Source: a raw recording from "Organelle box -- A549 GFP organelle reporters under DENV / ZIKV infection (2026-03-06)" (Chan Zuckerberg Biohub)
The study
Live A549 human lung adenocarcinoma cells, each well carrying one GFP-tagged organelle marker, were imaged in 3D every 6 h on a spinning-disk confocal, either uninfected (two wells) or infected with Dengue or Zika virus. With this marker there are 17 uninfected, 9 Dengue and 9 Zika fields.

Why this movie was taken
It is one uninfected control field, well A3, for comparison with infected wells; it was not chosen for what it shows. Left: GFP-tagged VPS35, a marker for retromer/endosomes, as the archive's maximum projection, which may not span the whole cell depth; reduced in size, gamma 0.7, fixed contrast, brightest parts can saturate. Right: label-free phase reconstructed from brightfield, one plane, so the panels do not show the same depth. Scale 0.353 µm per pixel. Only 4 frames, at 0, 6, 12 and 18 h after the first; filming began a few hours after virus was added to the infected wells. Cells can move, divide or detach unseen between frames. Bleaching, drift and focus are uncorrected. Fields of one well may overlap and are not independent replicates.

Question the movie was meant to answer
Without virus, how do VPS35-GFP distribution and brightness, and the cells' number, shape and position, compare across the four time points?

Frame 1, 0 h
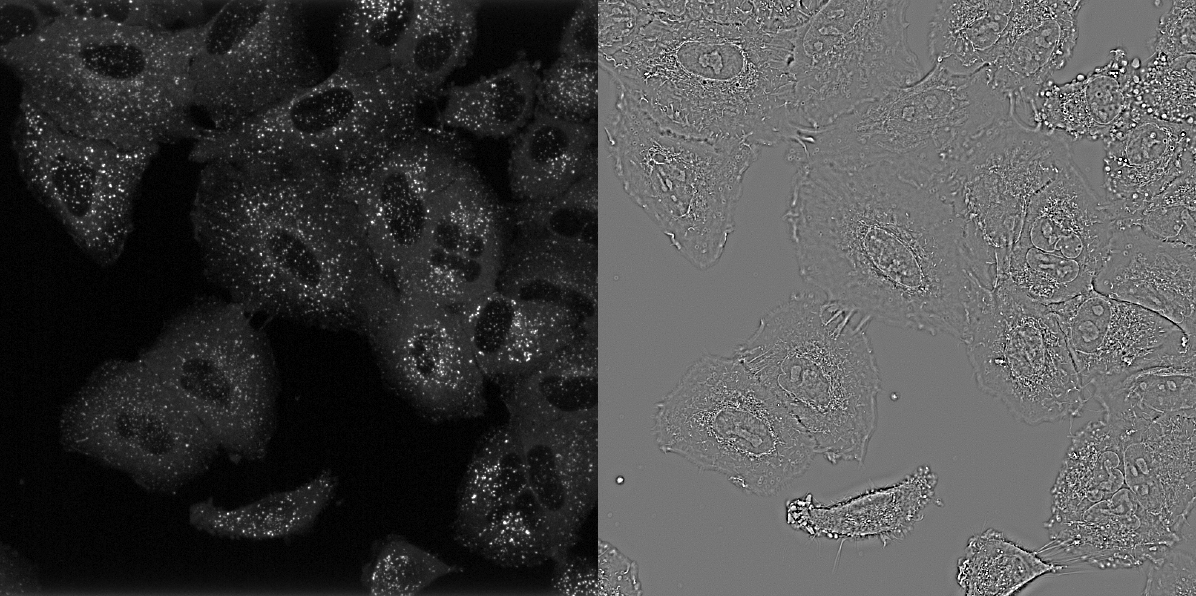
These A549 lung epithelial cells are sorting endosomal cargo in the steady state, with VPS35-GFP split between membranes and cytosol. From other work, VPS35 is the backbone of retromer: with VPS26 and VPS29 it is recruited from the cytosol onto endosomes by partners such as Rab7 and SNX3 (PMC6031384), and it helps return receptors to the Golgi or plasma membrane before they reach lysosomes. That fits the pattern here: hundreds of discrete puncta, most likely retromer-coated endosomes, stand out from a dimmer cytosolic haze that is largely excluded from nuclei. Puncta also overlie the nuclei, roughly 5 to 25 on each; they probably lie above or below them in the projection.

Cells differ. In the broad, flat cells endosomes scatter widely but thin out toward the lamella; in some compact cells they crowd beside the nucleus, as expected if dynein gathers them near the microtubule-organizing centre. Greater thickness there would also concentrate signal.

The layer is subconfluent, covering about 70% of the field, with well-spread cells joined around cell-free gaps and thin fibres bridging some neighbours. A narrow, phase-contrasty cell in the gap is less spread, perhaps migrating, retracting or stressed, and several compact cells at the upper right carry refractile bodies along their edges. No mitotic figure is obvious. Without virus, this series tests how much retromer distribution and cell arrangement change through growth and movement alone.

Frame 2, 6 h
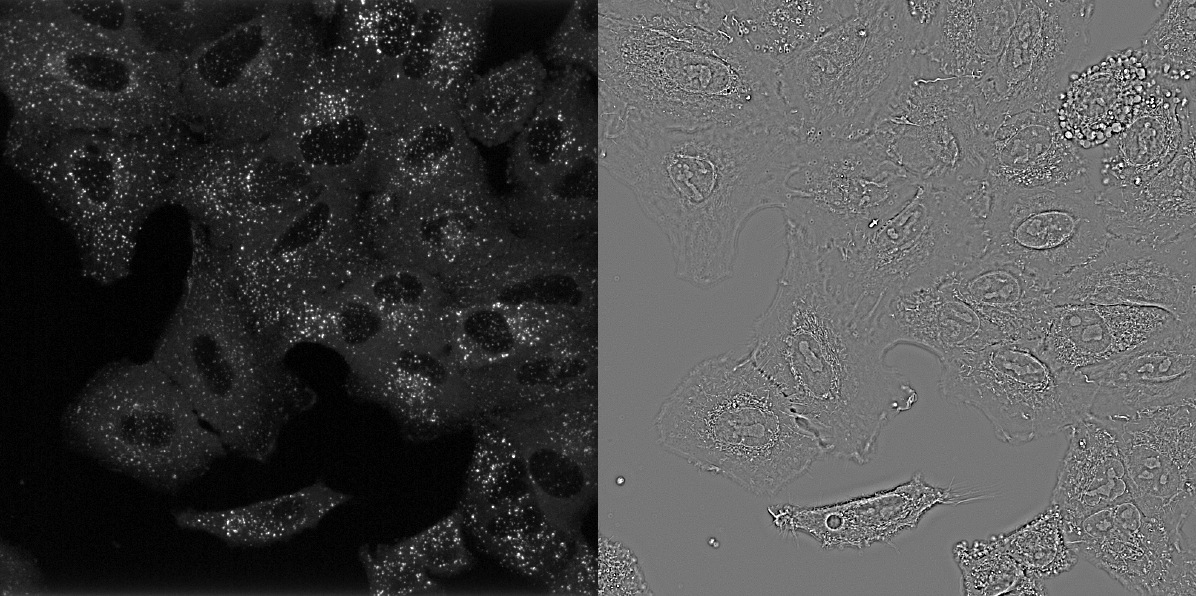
The sheet is closing its gaps while the endosomes keep their punctate retromer. One cell of the isolated pair has elongated toward the main layer and now joins it, pulling partly away from its partner, where a slit has opened along their border. Smooth concave edges beside this new bridge suggest actomyosin tension between anchored points.

The central region holds more nuclei than before. Division, migration inward or both could explain this; the two close nuclei near the gap might be sisters, but no division was captured.

VPS35-GFP shows no clear overall brightening or dispersal: puncta per cell area are unchanged, at about 64 per 1000 µm². In several crowded cells, endosomes are more strongly gathered on one side of the nucleus, probably through dynein transport as cells repack, though local thickness may contribute.

The narrow cell remains attached with fine projections, making imminent detachment less likely. Across the field, at the upper right, a cell has rounded up without detaching. Refractile bodies edged this group of cells at 0 h too, so they need not signal a new injury; the cell is not fragmented, and retraction, stress or approach to mitosis could each explain its rounding.

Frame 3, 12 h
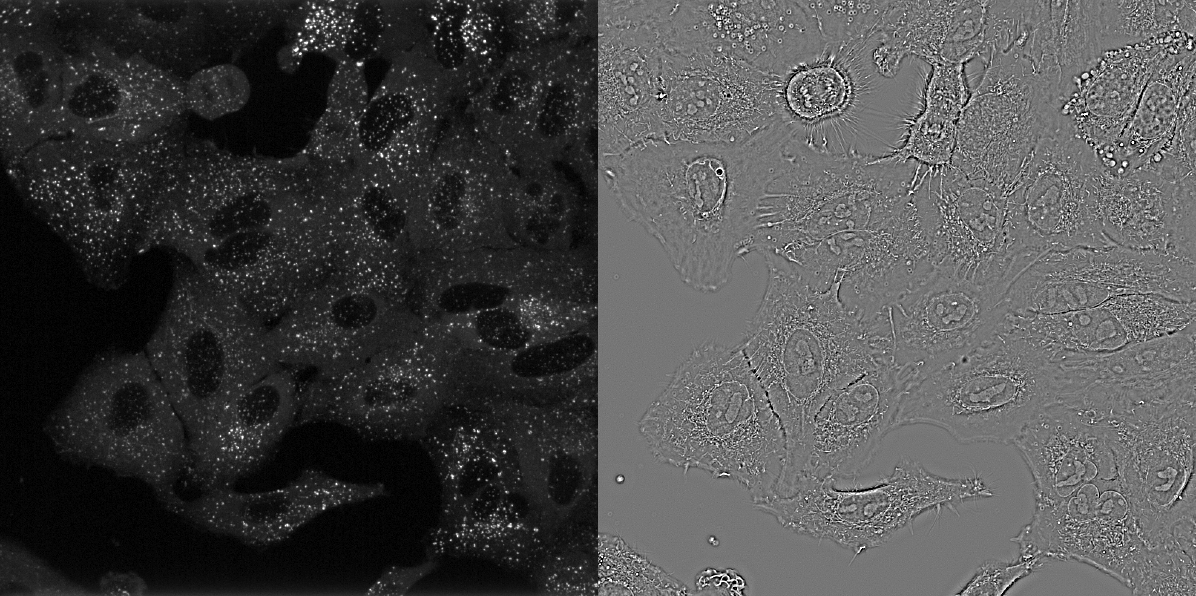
A cell is dividing at the edge of a new gap while its neighbours keep filling the older one. It has rounded up on radial retraction fibres, which mark its former footprint, and holds two parallel bars about 9 µm apart, seen in phase and as dark bands that exclude VPS35-GFP. These are most likely separating chromosome sets in anaphase, although DNA is unlabelled. Retromer stays at least partly punctate through this: more than twenty mostly dim puncta lie between and around the bars, over a brighter haze expected of a thick cell. In other epithelia, mitotic cells use actomyosin contraction and internal pressure to make room for division (PMC4696517); rounding here, with contraction of a spiky neighbour, probably helped open the gap.

In the lower gap, a cell now occupies the notch beside the former isolated pair, and the narrow cell has broadened and made contact there, so it was probably migrating rather than failing. The pair's border slit persists.

Retromer puncta persist across the layer without overall brightening. Several central cells have more scattered endosomes, probably as they spread, while a juxtanuclear cluster remains in another. Two flatter cells edged with refractile bodies occupy the position of the cell that had rounded up at 6 h; it probably respread or divided rather than died, though its identity is uncertain.

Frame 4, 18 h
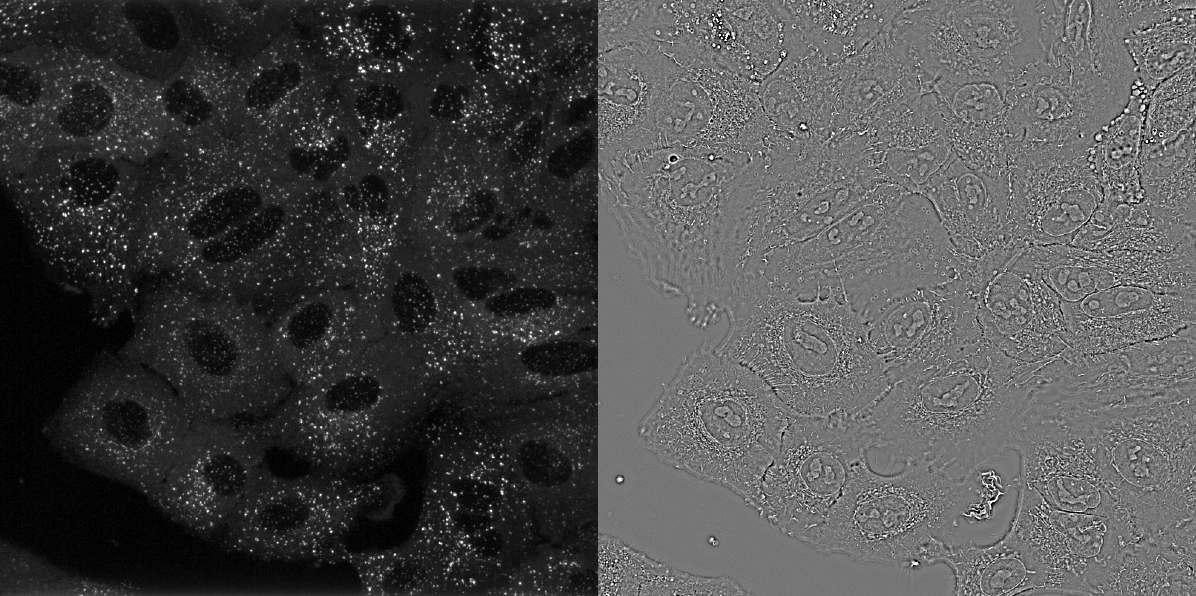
The layer has closed most of its internal gaps by spreading and division, while retromer stays on its endosomes. Cells now cover nearly 90% of the field; the large space outside the pair remains open, where the pair's outer edge has advanced only a few micrometres. The upper gap is gone: flat cells with intact, VPS35-excluding nuclei occupy it. Two of these nuclei, about 32 µm apart, lie on either side of the dividing cell's former position and roughly along its division axis, so they are probably its daughters, now respread, though cytokinesis was missed and neighbours also moved in.

Below, the formerly narrow cell has become broad and polygonal within a continuous margin, and the pair's border slit has largely closed. A shrivelled body with dim, diffuse VPS35-GFP in the remaining hole is probably a dying cell or remnant.

Two closely apposed central nuclei, already paired at 12 h, are separated by a fine phase line that runs between them and on past both ends. This favours two abutting cells, possibly sisters, over one binucleate cell, although VPS35-GFP shows no dark boundary there.

VPS35-GFP puncta remain abundant, without consistent brightening. Endosomes crowd beside nuclei in some compact cells and stay sparse in flatter ones, so without virus their arrangement varies with cell shape and crowding while the punctate pattern persists.

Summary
From other work, retromer cycles between the cytosol and endosomal membranes, where it rescues receptors from lysosomal degradation. VPS35-GFP shows both pools here: scattered puncta, probably endosomes, over a cytosolic haze that is largely excluded from nuclei. At 0 h the A549 cells form a subconfluent layer with an isolated pair and a narrow, poorly spread cell. By 6 h one of the pair has bridged to the main sheet, and endosomes crowd beside nuclei in several packed cells. By 12 h the narrow cell has spread into contact, while an upper gap opens beside a rounded cell whose two parallel, VPS35-excluding bars indicate anaphase. By 18 h that gap is filled, probably in part by the two daughters, and the lower cells share a continuous margin. Mainly internal gaps close; the large space at the lower left stays open and the pair's outer edge barely advances. Throughout, the punctate retromer pattern persists.

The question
The movie answers this for one field. VPS35-GFP stays punctate plus cytosolic: puncta number 63 to 67 per 1000 µm² of cell area at every time, and the median signal within cells varies by only about 5%. Cell cover rises from about 69% to 88%. Two other uninfected fields behave alike, with cover rising from about 68 to 89% and 72 to 96% and puncta steady at 58 to 68 per 1000 µm². Cell thickness, focus and bleaching could still hide modest changes. Endosome position varies from cell to cell, with juxtanuclear crowding clearest at 6 h and more scatter in central cells at 12 h. More nuclei are visible at 18 h than at 0 h, about 35 against 27 by eye; one division is well supported, but its share cannot be separated from inward migration. Shape and position changed most: bridging at 6 h, rounding and gap opening at 12 h, polygonal cells and filled gaps at 18 h. Three fields from two wells cannot give the full normal range.

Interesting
1. The anaphase cell at 12 h keeps VPS35-GFP puncta, some of them between the separating chromosome sets, but few are bright and the haze is stronger. Retromer may stay on endosomes through division, with dimming due to partial release, smaller endosomes or a tall cell blurring its puncta. Confidence is high for anaphase, moderate for persistence and low for any release. Full-depth stacks every few minutes, with DNA and EEA1 or Rab5 labels, would test this.

2. Cells differ in puncta: those at the lower right and upper edge keep coarse, bright ones, while the isolated pair keeps fine ones with about half the median brightness. This could reflect expression level, thickness or a lasting difference in endosome size. The difference is clear, its cause is not. Tracking lineages while measuring total VPS35-GFP and endogenous VPS35 would separate these.

3. Compact cells at the upper right carry large refractile bodies along their edges in all four frames, most strikingly at 6 h, without matching large VPS35-GFP structures. They could be surface blebs on poorly spread cells, lipid droplets, swollen lysosomes or lamellar bodies, which A549 cells make in long-term culture (PMC5085087). In another field of this well, similarly studded cells at 0 h give way to flat cells by 6 h, which favours surface blebs over dying cells. Confidence is low, because the panels differ in depth. Neutral-lipid, LAMP1 and membrane dyes in matched planes would distinguish them.

